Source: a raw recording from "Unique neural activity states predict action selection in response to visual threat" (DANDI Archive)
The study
Behaving adult Drosophila were repeatedly shown a looming visual object, a model of an approaching threat, while brain-wide calcium signals were recorded by volumetric two-photon imaging. It asks how a visual threat changes activity across the brain, and how brain state relates to the action the fly then takes.

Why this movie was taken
It is one fly (fly-241) of a collection made to compare stimulus-related activity across flies; it was not chosen for what it shows. The view is the central brain with the optic lobes at either side. Left: GCaMP6f fluorescence (brighter with calcium), fixed contrast. Right: dF/F against the first 1.5 s, orange up, blue down, black zero, range ±5.4%. The clip is an average of 198 presentations, 0 to 7 s in 0.1 s steps; the loom runs from 2.0 to about 3.0 s (alignment good to about 0.5 s). Presentations came about every 7.5 s. Volumes took 0.532 s, with 0.2 s Gaussian weighting, so fast timing is blurred. Signal is averaged over 150 µm of depth; single cells are not resolved. Pixels 1.31 µm. Slow drift was removed, motion was not corrected: paired orange and blue edges can be movement, faint mottling is photon noise, and an even change outside the brain is probably stray screen light. Single trials and fly movements cannot be seen.

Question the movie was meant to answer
Does the average calcium signal change around the looming stimulus, and if so where, when and in which direction?

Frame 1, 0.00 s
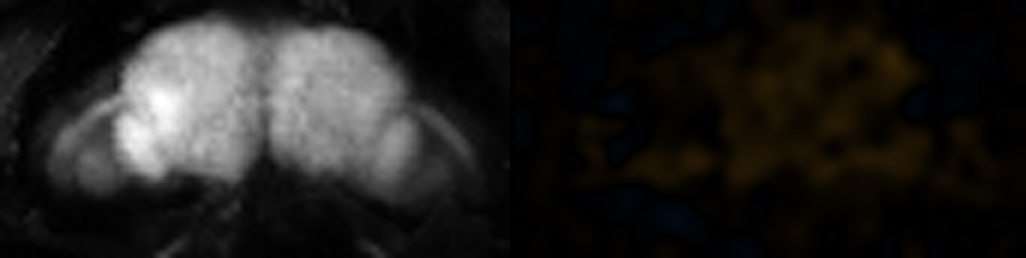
This is the brain of a behaving fly, about two seconds before a simulated threat begins to expand. The two halves of the central brain meet at the midline, flanked by the optic lobes. The viewing axis is not stated, so in these notes "dorsal" is my label for the rounded margin away from the optic lobes and "ventral" for the opposite margin. From other work, motion circuits in the optic lobe feed looming-sensitive columnar neurons such as LC4 and LPLC2, whose axons converge on optic glomeruli in the lateral central brain (PMC5293491). There they contact descending neurons, including the giant fiber, which drive escape through the ventral nerve cord. Active neurons admit calcium, which GCaMP6f reports, so the experiment asks whether the loom stays within this visual pathway or spreads to wider networks tied to arousal and action.

Resting GCaMP6f fluorescence is strong in the central brain and dimmer in the optic lobes. One lateral region is brightest, but indicator level, tissue depth or head tilt could explain that as well as activity could. Against its own early average, calcium is only faintly and patchily raised, by about half a percent, more in the hemisphere opposite that brightest region. The brain is therefore near baseline, not silent. Looms recur about every 7.5 s, so the slight elevation could carry over from the end of the previous cycle, though residual drift or noise could also produce it.

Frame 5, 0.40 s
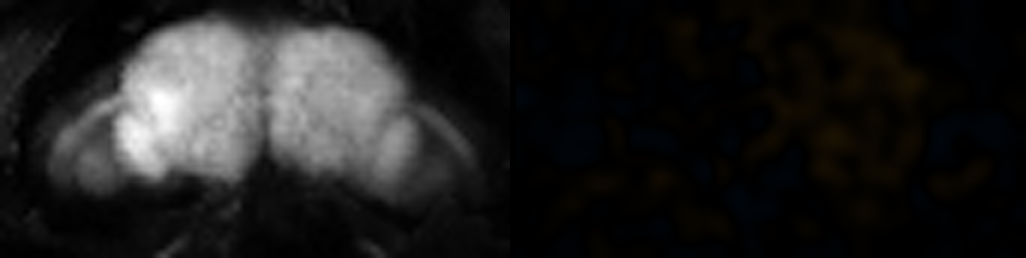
Calcium across the central brain is settling during this pre-loom interval. The faint elevation thins steadily and by 0.40 s has largely reached zero, with slightly negative patches near the midline and in the hemisphere containing the brightest resting region. The opposite hemisphere keeps a weak excess of about a quarter of a percent. No optic-lobe or glomerular response stands out, as expected with the loom still about 1.6 s away.

A carry-over from the previous cycle remains possible, but the steady decline does not prove it, because temporal weighting makes noise and slow drift fade just as smoothly. If it is a carry-over, GCaMP6f unbinding is probably too fast to explain it more than four seconds after the last loom ended; lingering network activity, neuromodulation or continued movement would be likelier guesses. Reaching zero does not mean neurons have fallen silent: zero is the average of this very period, so a falling signal must cross it. The hemispheric difference is too small to interpret as lateralised processing.

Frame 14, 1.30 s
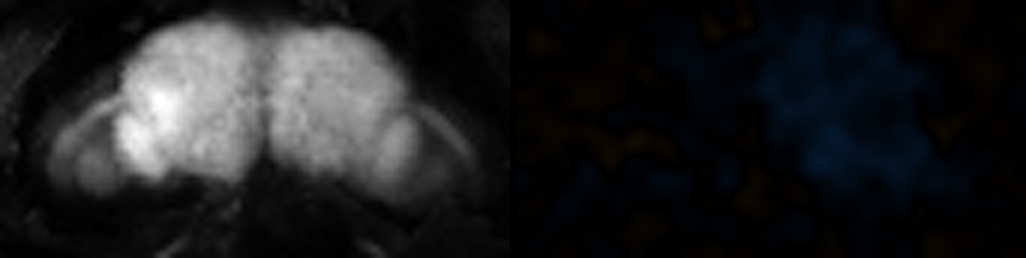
Calcium in one half of the central brain, the half opposite the brightest resting region, keeps falling before the loom arrives. Its weak excess fades, passes through zero near 0.8 s and becomes a broad deficit of under about a percent by 1.30 s. The other half stays patchily near zero, and no optic-lobe or glomerular response emerges, so the threat pathway gives no resolved sign of early engagement.

Because the baseline includes this interval, the deficit means activity below its own recent average, not demonstrated inhibition. A broad fall without paired edges favours a slow change in neuropil activity over tissue shift. Lingering network or movement-related activity may still be subsiding, but residual drift, or motion in depth, could look similar. That the same hemisphere was high and is now low is one slow trend, not two findings: a signal that falls through its own baseline period must start above it and end below. The trend is nevertheless largely confined to one half. It could reflect uneven recovery or uneven imaging depth, and is not evidence of lateralised threat processing.

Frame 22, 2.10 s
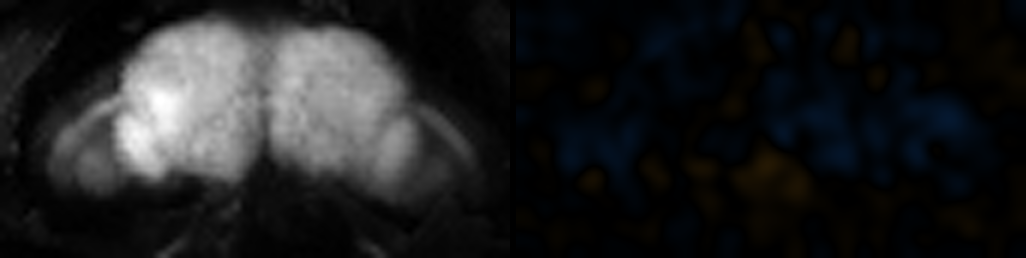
The brain reaches nominal loom onset still near baseline, with no resolved threat response. The broad calcium deficit in the hemisphere opposite the brightest resting region deepens until about 1.5 to 1.6 s, to roughly 0.6 to 0.8%, and reaches toward its lateral side. It then lifts, at first mostly dorsally, and by 2.1 s about half of it is gone, leaving a weaker lateral and ventral remnant. The other hemisphere, near zero until then, dips slightly in its lateral part by 2.0 to 2.1 s, so the asymmetry softens and looks less like a fixed lateral difference.

The recovery starts before nominal onset and is well under a percent. Alignment error and temporal blurring prevent assigning it to the loom. A ventral midline rise appears from 1.8 s and reaches about half a percent; it lies at the dim brain edge, and thin deficits now form along the dorsal margin and outer optic lobe, so slight tissue movement is a likelier source than neural activity. An early loom is still small, and from other work LPLC2 and the giant fiber respond mainly later in expansion.

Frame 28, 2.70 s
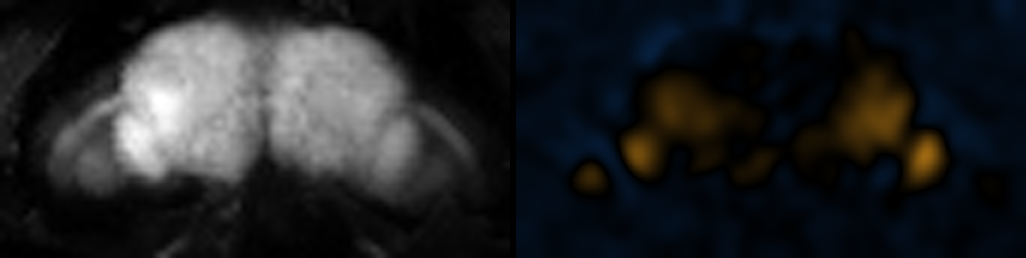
The threat response now emerges in both hemispheres. Until about 2.4 s only sub-percent changes occur: thin deficits along the dorsal margin and outer optic lobes face a gain at the ventral midline, as a slight shift of the brain would produce. From 2.5 s calcium rises in a compact lateral region at the optic lobe–central brain border, and in the adjoining central brain, opposite the brightest resting region. By 2.6 s the other hemisphere shows a similar pattern, and by 2.7 s the lateral foci reach roughly 2.5% and 3.3%, with a smaller focus within one optic lobe.

The paired lateral foci fit the lobula or optic glomeruli, where LC4 and LPLC2 axons would deliver looming signals, but depth averaging prevents identifying either. Central neuropil rises almost together with them, so recruitment already extends beyond a narrow input site; the order of spread and the hemispheric lead, well under 0.1 s, are unresolved. Near-mirror symmetry argues against sideways tissue shift. The even fall outside the brain is probably screen light dimming, not inhibition. The ventral midline rise fades as the foci grow, so it was not the start of this response.

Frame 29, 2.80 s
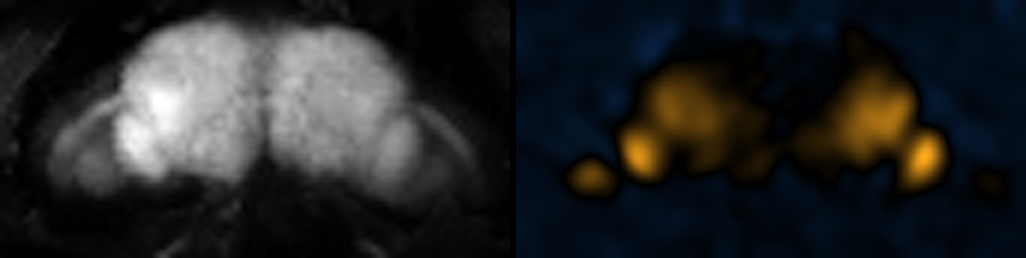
The threat response is strengthening rapidly as the loom nears full size, mostly within the territory already recruited. In 0.1 s the paired lateral foci climb from roughly 2.5 and 3.3% to about 4.6 and 5.4%, strongest opposite the brightest resting region, while the adjoining central neuropil rises by three quarters, to about 2.6% and 3.7% at its strongest, and fills in slightly toward the midline. Because focus and central territory grow by similar proportions, the frames show joint amplification rather than a wave travelling inward, although sampling blur could hide a short relay.

Accelerating growth suits looming-sensitive input, which in other work increases as edges expand faster and cover more of the eye. The central rise probably mixes visual targets with arousal or movement-related activity, which an average cannot separate. The optic-lobe focus strengthens, and a much fainter counterpart now appears in the opposite lobe, so this component looks bilateral. Its inequality is not reliable, because the change map damps dim tissue and that lobe is the dimmest. The dorsal midline stays near baseline: recruitment is broad, not brain-wide.

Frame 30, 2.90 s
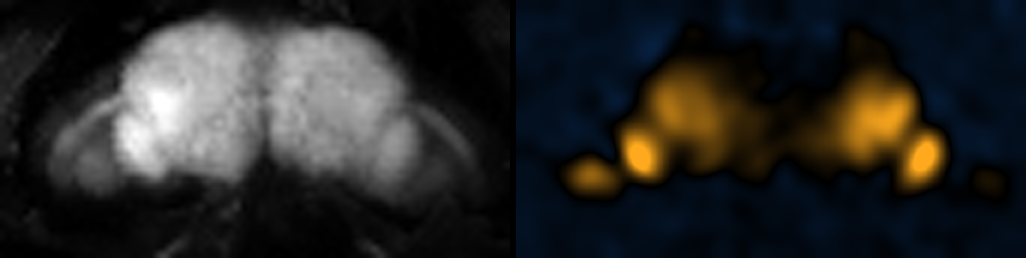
Threat-evoked calcium keeps climbing as the loom nears full size, and the lateral input sites and central brain still grow together. Opposite the brightest resting region, lateral central neuropil rises from roughly 3.7% to about 5% in 0.1 s, while its partner in the other hemisphere rises from 2.6% to 3.7%. Both lateral foci now exceed the 5.4% display limit of the change map, but the fluorescence itself shows them near 7%, up by a third to a half, the same proportion as central neuropil. Joint amplification therefore continues.

The hemispheric gap in the central brain could mean stronger drive or motor-related activity on one side. But dF/F divides by resting fluorescence: in absolute fluorescence the brighter half gains at least as much, so the gap is no evidence of stronger drive. The larger optic-lobe focus grows by about as much in proportion as its neighbours. Weak activity now extends through ventral neuropil toward the midline, consistent with broader or cross-hemisphere recruitment; from other work the giant fiber also receives visual signals from the opposite eye (PMC10263144). The dorsal midline still stays near baseline.

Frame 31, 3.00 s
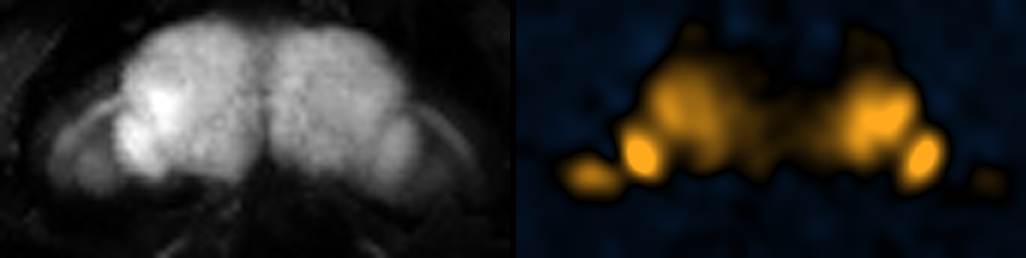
Threat-evoked calcium is still building as the loom reaches its nominal full size, but more slowly, and the response is broadening within the central brain. In the hemisphere with the brightest resting region, lateral neuropil rises from about 3.7% to 4.4%, roughly a fifth, while neuropil nearer the midline gains about a third. Weak activity across the ventral midline also strengthens, while the dorsal midline stays near baseline. This favours growing recruitment beyond the visual input sites, perhaps premotor, arousal or movement-related, though depth averaging cannot identify the circuits.

Central neuropil in the other hemisphere now also exceeds the display limit of the change map. Fluorescence puts it slightly above 5%, and both lateral foci near 8%. The foci gained about 2% in the previous 0.1 s but only about 1% in this one, so they are approaching their peak even though their saturated cores widen. Both optic-lobe foci still gain. Calcium accumulation, indicator kinetics and temporal blurring could all carry the rise to the end of expansion, so it need not mean that firing is still accelerating.

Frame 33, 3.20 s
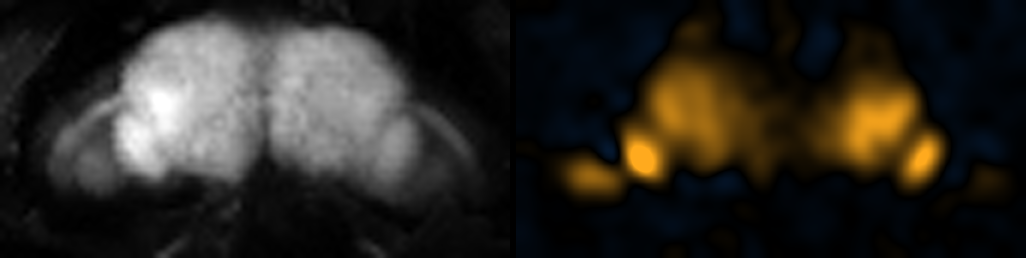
The threat response has passed its peak and begins to subside just after the loom's nominal end, but not everywhere at once. Opposite the brightest resting region, lateral central neuropil holds at 3.10 s, then drops below the display limit to about 5% by 3.20 s, while the neighbouring focus's saturated core shrinks steadily. The other lateral focus stays saturated, and its adjoining lateral neuropil slips slightly while the more medial band roughly holds. Once expansion stops, looming-sensitive neurons probably lose drive; indicator decay and blurring make the fall look slower than the firing change.

The larger optic-lobe focus also eases. Screen-related signal outside the brain moves back toward zero, opposite to these falls, so stray light does not explain them. Faint activity strengthens in dorsal neuropil and appears near the dorsal midline, possibly later network or movement-related recruitment, but returning screen light could contribute to changes this small.

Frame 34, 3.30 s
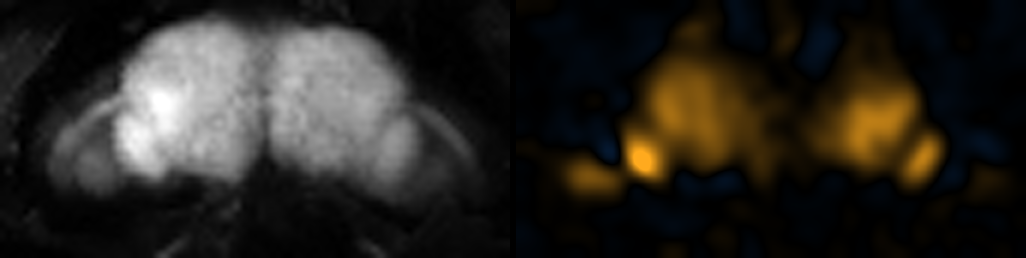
The threat response is now collapsing quickly in the hemisphere that led slightly, opposite the brightest resting region. In 0.1 s its lateral central neuropil falls from about 5% to 4%, and the neighbouring focus drops from above the display limit to about 4%. Both dim in place, which suits lost drive better than tissue shift. A loss this steep despite blurring and GCaMP6f unbinding suggests that firing there dropped sharply once expansion stopped, as expected if looming-sensitive neurons feed it.

The other hemisphere declines more slowly: its central neuropil eases by perhaps a tenth, and its focus, which had peaked at a similar 8%, loses only about a sixth and keeps a shrinking saturated core. Resting brightness scales response size but not fractional decay, so dF/F scaling cannot account for this difference in timing. Longer-lasting input or movement-related activity might, but so could hemispheres tilted across imaging depths and sampled at different moments. Weak activity nearer the midline falls less than the lateral neuropil, so recruitment there may outlast the lateral input.

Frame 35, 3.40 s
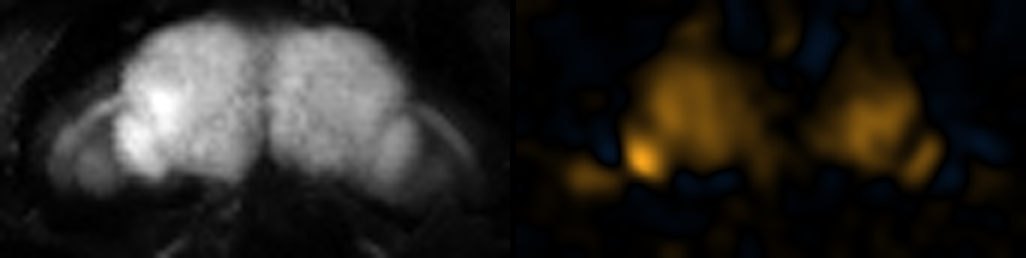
The threat response keeps collapsing opposite the brightest resting region, and the lateral focus is now emptying faster than the central neuropil beside it. In 0.1 s the focus falls from about 4% to 2.3%, while lateral central neuropil drops from about 4% to under 3%. The weaker neuropil nearer the midline loses about a third as well, so it does not outlast its lateral neighbour as I suggested. A faster fall in the focus fits visual input ending before downstream or movement-related activity, although different sampling depths could shift the apparent timing.

A drop of over two fifths in 0.1 s is fast for GCaMP6f unbinding alone, whose half-time in vitro is about 0.29 s at 20 °C and 0.06 s at 37 °C (PMC5138832). Inhibition pulling calcium toward or below baseline may contribute, as could tissue movement in depth.

The other hemisphere still declines more gently. Its focus dips just below the display limit, its optic-lobe focus fades, and its central neuropil eases to about 3%, so the two central responses are now similar in size: their earlier gap closed through timing, not just scaling.

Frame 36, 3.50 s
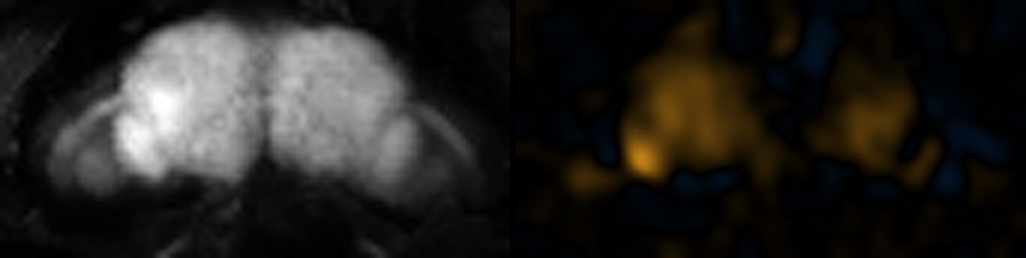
Calcium opposite the brightest resting region is now falling across the whole recruited territory, so the threat response there is ending in central neuropil as well as at the visual input site. In 0.1 s the lateral focus drops from about 2.3% to 1%, lateral central neuropil from just under 3% to about 1.8%, and the weak medial band by half.

The fractional loss is growing, whereas passive decay toward baseline would keep it steady. The sliver between focus and central neuropil has just dipped below zero. Both suit calcium heading under the clip's baseline, perhaps through inhibition or adaptation after strong drive. But this side already sat below that baseline before the loom, and temporal weighting rounds a sudden stop into an accelerating fall, so neither observation requires inhibition; movement in depth also remains possible.

The other hemisphere still declines gently: its focus eases to about 4% and its central neuropil to roughly 2.5%. The hemisphere with the weaker fractional central response at first is therefore now the more active, probably through slower termination rather than new recruitment.

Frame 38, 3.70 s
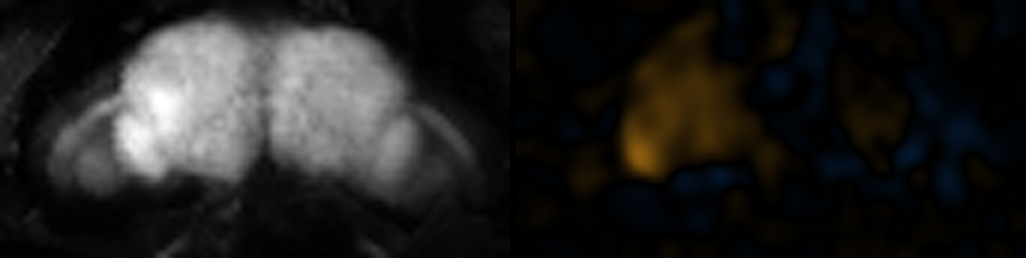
The threat response is nearly over in the hemisphere opposite the brightest resting region, while the other half keeps a modest, slowly fading activation. On the first side, central calcium drops from about 1.8% to 1.1% and then to roughly 0.7% at its strongest, so the fall is slowing as it nears baseline. That fits calcium clearance and indicator decay after drive has ended, and the growing fractional loss I noted at 3.50 s does not continue in the core of central neuropil.

The lateral focus there all but disappears, and the small dip beside it deepens and joins weak deficits in the adjoining optic lobe. These remain under a percent, much like this side's pre-loom deficit, so they may be a return to that state rather than inhibition.

In the other hemisphere, the focus eases from about 4% to 3% and central neuropil from 2.5% to just under 2%, in shrinking steps that make a shoulder rather than a collapse. Lingering network or movement-related activity could sustain it, though uneven sampling depth remains possible.

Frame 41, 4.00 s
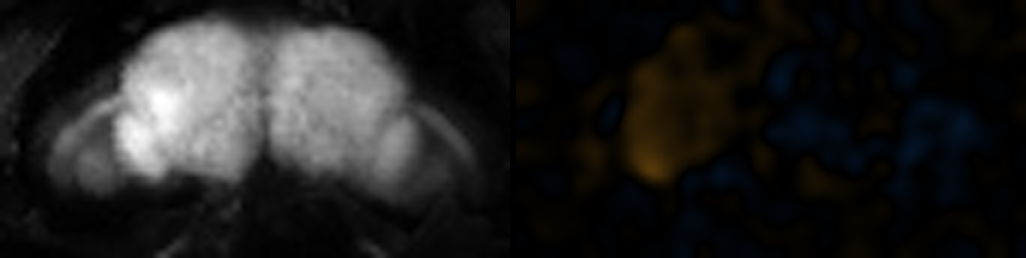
The threat response is still fading in the hemisphere with the brightest resting region, the only one clearly active. From 3.70 to 4.00 s its lateral focus falls from about 3% to 1.7%, and its central neuropil by about half, to 1% or less. The halving time of about 0.3 s is within reach of GCaMP6f unbinding (about 0.29 s at 20 °C in vitro, PMC5138832). But the steps do not shrink as passive decay requires: the neuropil falls at a nearly constant rate, and the focus slightly faster with time after its earlier shoulder. Some weak input or movement-related activity may therefore have lingered here and be ending now, although temporal blurring and sampling depth limit that reading.

In the opposite hemisphere, the last half percent of central activity disappears. Weak deficits broaden near the midline and around the emptied lateral focus, still under a percent and patchy, resembling this side's pre-loom state more than new inhibition.

This side empties first, yet it held the longer-lasting excess at the clip's start, which argues against that excess being a simple tail of the preceding response.

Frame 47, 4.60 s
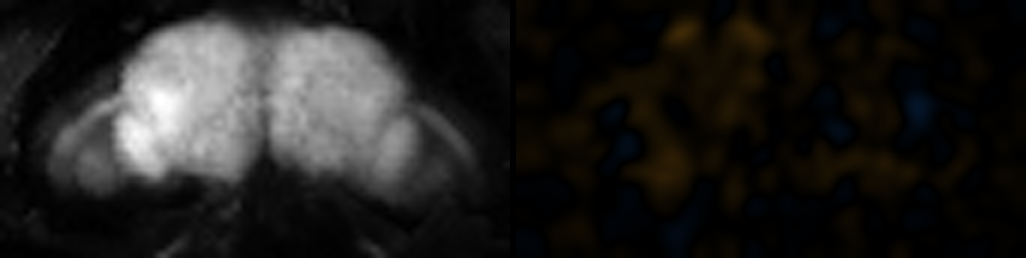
The threat response has now effectively ended in both hemispheres, about 1.5 s after expansion stopped. In the hemisphere with the brightest resting region, the lateral focus fades from about 1.7% to well under a percent by 4.30 s, and central neuropil thins to a patchy residue of about half a percent or less. The decline levels off only after about 4.2 s, which suits clearance and indicator unbinding once any lingering drive has gone, with no renewed activity in the foci.

In the opposite hemisphere, the weak deficit holds until about 4.30 s, then lifts to near zero by 4.60 s except for a small lateral remnant. So it was brief, which weakens my reading of it as a return to the pre-loom state; a short undershoot from adaptation or inhibition is possible, as is slow noise. Two dorsal patches brighten slightly from 4.40 s, but at the brain's edge small tissue movement is as plausible as neural activity.

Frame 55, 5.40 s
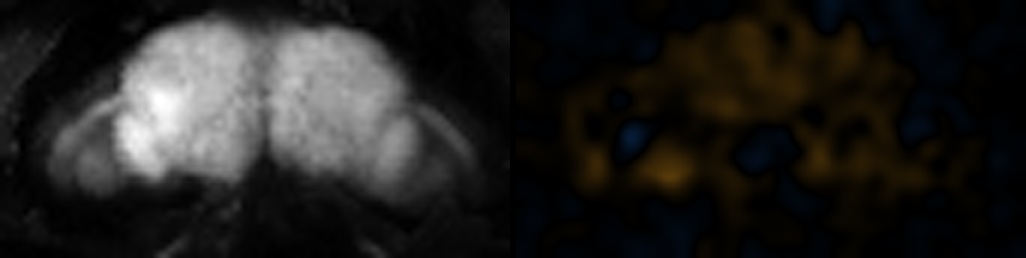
With the threat response over, a weak, slower calcium rise is building in a different part of the brain. From 4.60 to 5.40 s, the scattered dorsal excess merges into a broad band across both hemispheres and the dorsal midline, which had stayed near baseline during the loom. It remains under about a percent. Its spread into dorsal neuropil makes edge movement, which I favoured at 4.60 s, less sufficient as an explanation. Delayed arousal, neuromodulation or post-loom movement could drive it, but slow drift is possible. The optic lobe on the side of the brightest resting region rises by a similar half percent; the other does not.

Small ventral excesses also strengthen on both sides, clearest at about 1.7% below the brightest resting region. A deficit of about 1% beside that patch and a weaker one near the ventral midline resemble paired edges, so slight tissue movement may contribute here; I would not call them inhibition.

The next loom is about four seconds away. If this rise persists, it could feed the faint excess at the clip's start, which would then be a late component rather than a simple tail.

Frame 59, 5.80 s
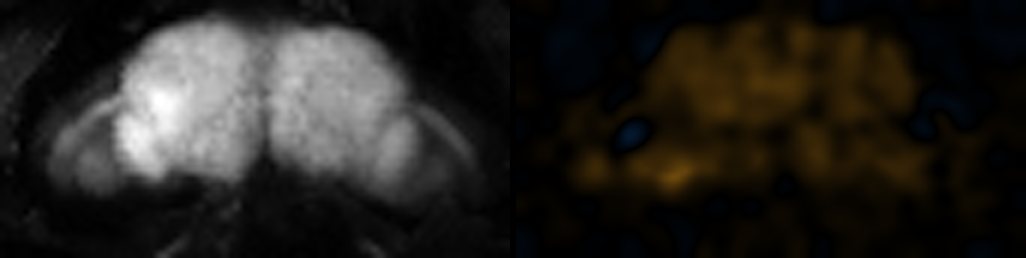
The weak late rise is becoming a general elevation of central brain calcium, unlike the loom response, which centred on the lateral foci. From 5.40 to 5.80 s, the dorsal band strengthens steadily to about 1% and evens out across both hemispheres, while ventral neuropil fills in; the deficit near the ventral midline vanishes by 5.60 s and turns into an excess of nearly 1%. The optic lobe beside the brightest resting region is raised about as much as the central brain, the opposite one hardly at all. The rise largely follows the brain's outline, so stray screen light does not explain it well, and without lateral foci neither does renewed looming drive. A shared arousal, neuromodulatory or movement-related influence is a reasonable guess; from other work, walking raises activity across the whole fly brain (PMC10168698). Slow drift or motion in depth could also raise the signal broadly.

The ventral excess below the brightest resting region grows to about 2% by 5.60 s and then holds, while the compact deficit beside it persists. That pair, with thin deficits along the dorsal margin, fits a shift of the brain by about 0.1 µm toward its ventral side, which could inflate the rim but not lift the interior.

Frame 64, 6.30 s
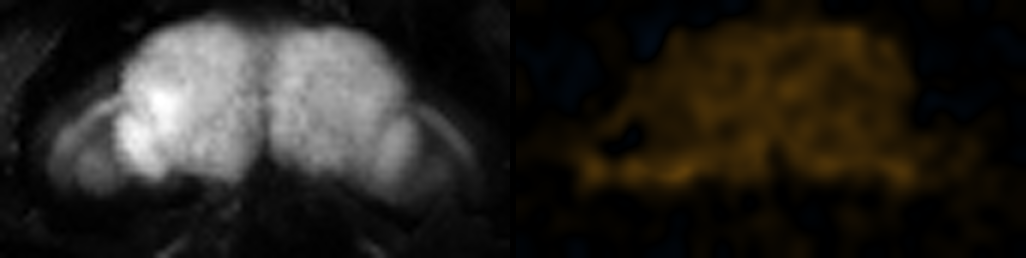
The late calcium rise is levelling off as a shared, nearly uniform elevation of the central brain. From 5.80 to about 6.10 s, the weaker stretches around the midline and in the hemisphere opposite the brightest resting region fill in. After that most of the pattern holds near 1%, higher along the ventral rim, though lateral neuropil above the brightest region already loses about a quarter by 6.30 s. Fairly even gain in both hemispheres, without renewed lateral foci, suits a diffuse influence such as arousal, neuromodulation or movement better than visual relay, though slow drift or motion in depth remains possible. Tissue outside the brain stays close to zero, so stray light still fits poorly.

Beside the brightest region, the compact deficit fades to nearly zero while the ventral excess next to it softens from about 2% to 1.6%. Their joint decline suggests a local displacement easing, so part of that excess was probably not neural; the brain's margins as a whole still look slightly displaced.

About 3.2 s before the next loom, the plateau makes it more plausible that this late component carries over into the clip's opening excess.

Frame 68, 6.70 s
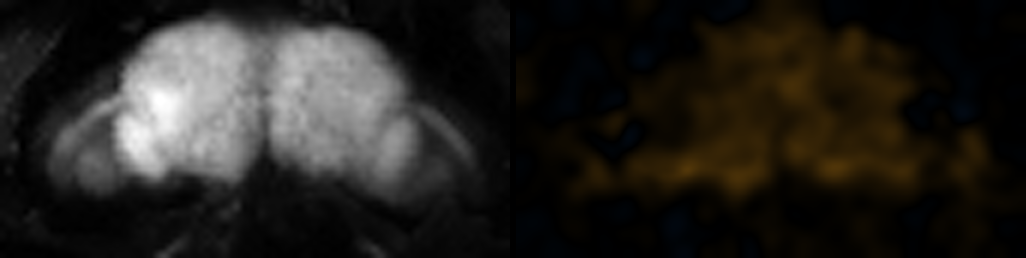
The late, diffuse elevation of central brain calcium has begun to subside, so the 6.30 s plateau was brief. The decline is uneven: lateral neuropil in the hemisphere with the brightest resting region empties first, falling from about 0.8% at 6.30 s to 0.3 to 0.4% by 6.70 s. The opposite hemisphere and the ventral midline still gain slightly until about 6.50 s, and only then weaken, keeping about 0.7 to 1%. A shared arousal- or movement-related influence may be fading, with regions releasing at different rates, but slow drift or motion in depth could do the same. The ventral rim stays strongest and the dorsal margin faintly negative, so a slight ventral shift of the brain, about 0.1 µm, still contributes at the edges.

The order matters because 7.5 s in this cycle corresponds to the clip's start, where the same hemisphere also reached zero first while its partner kept a weak excess. The opening excess is then most simply the end of this late component, recorded in the same stretch before the next loom, although that does not show what drives it.

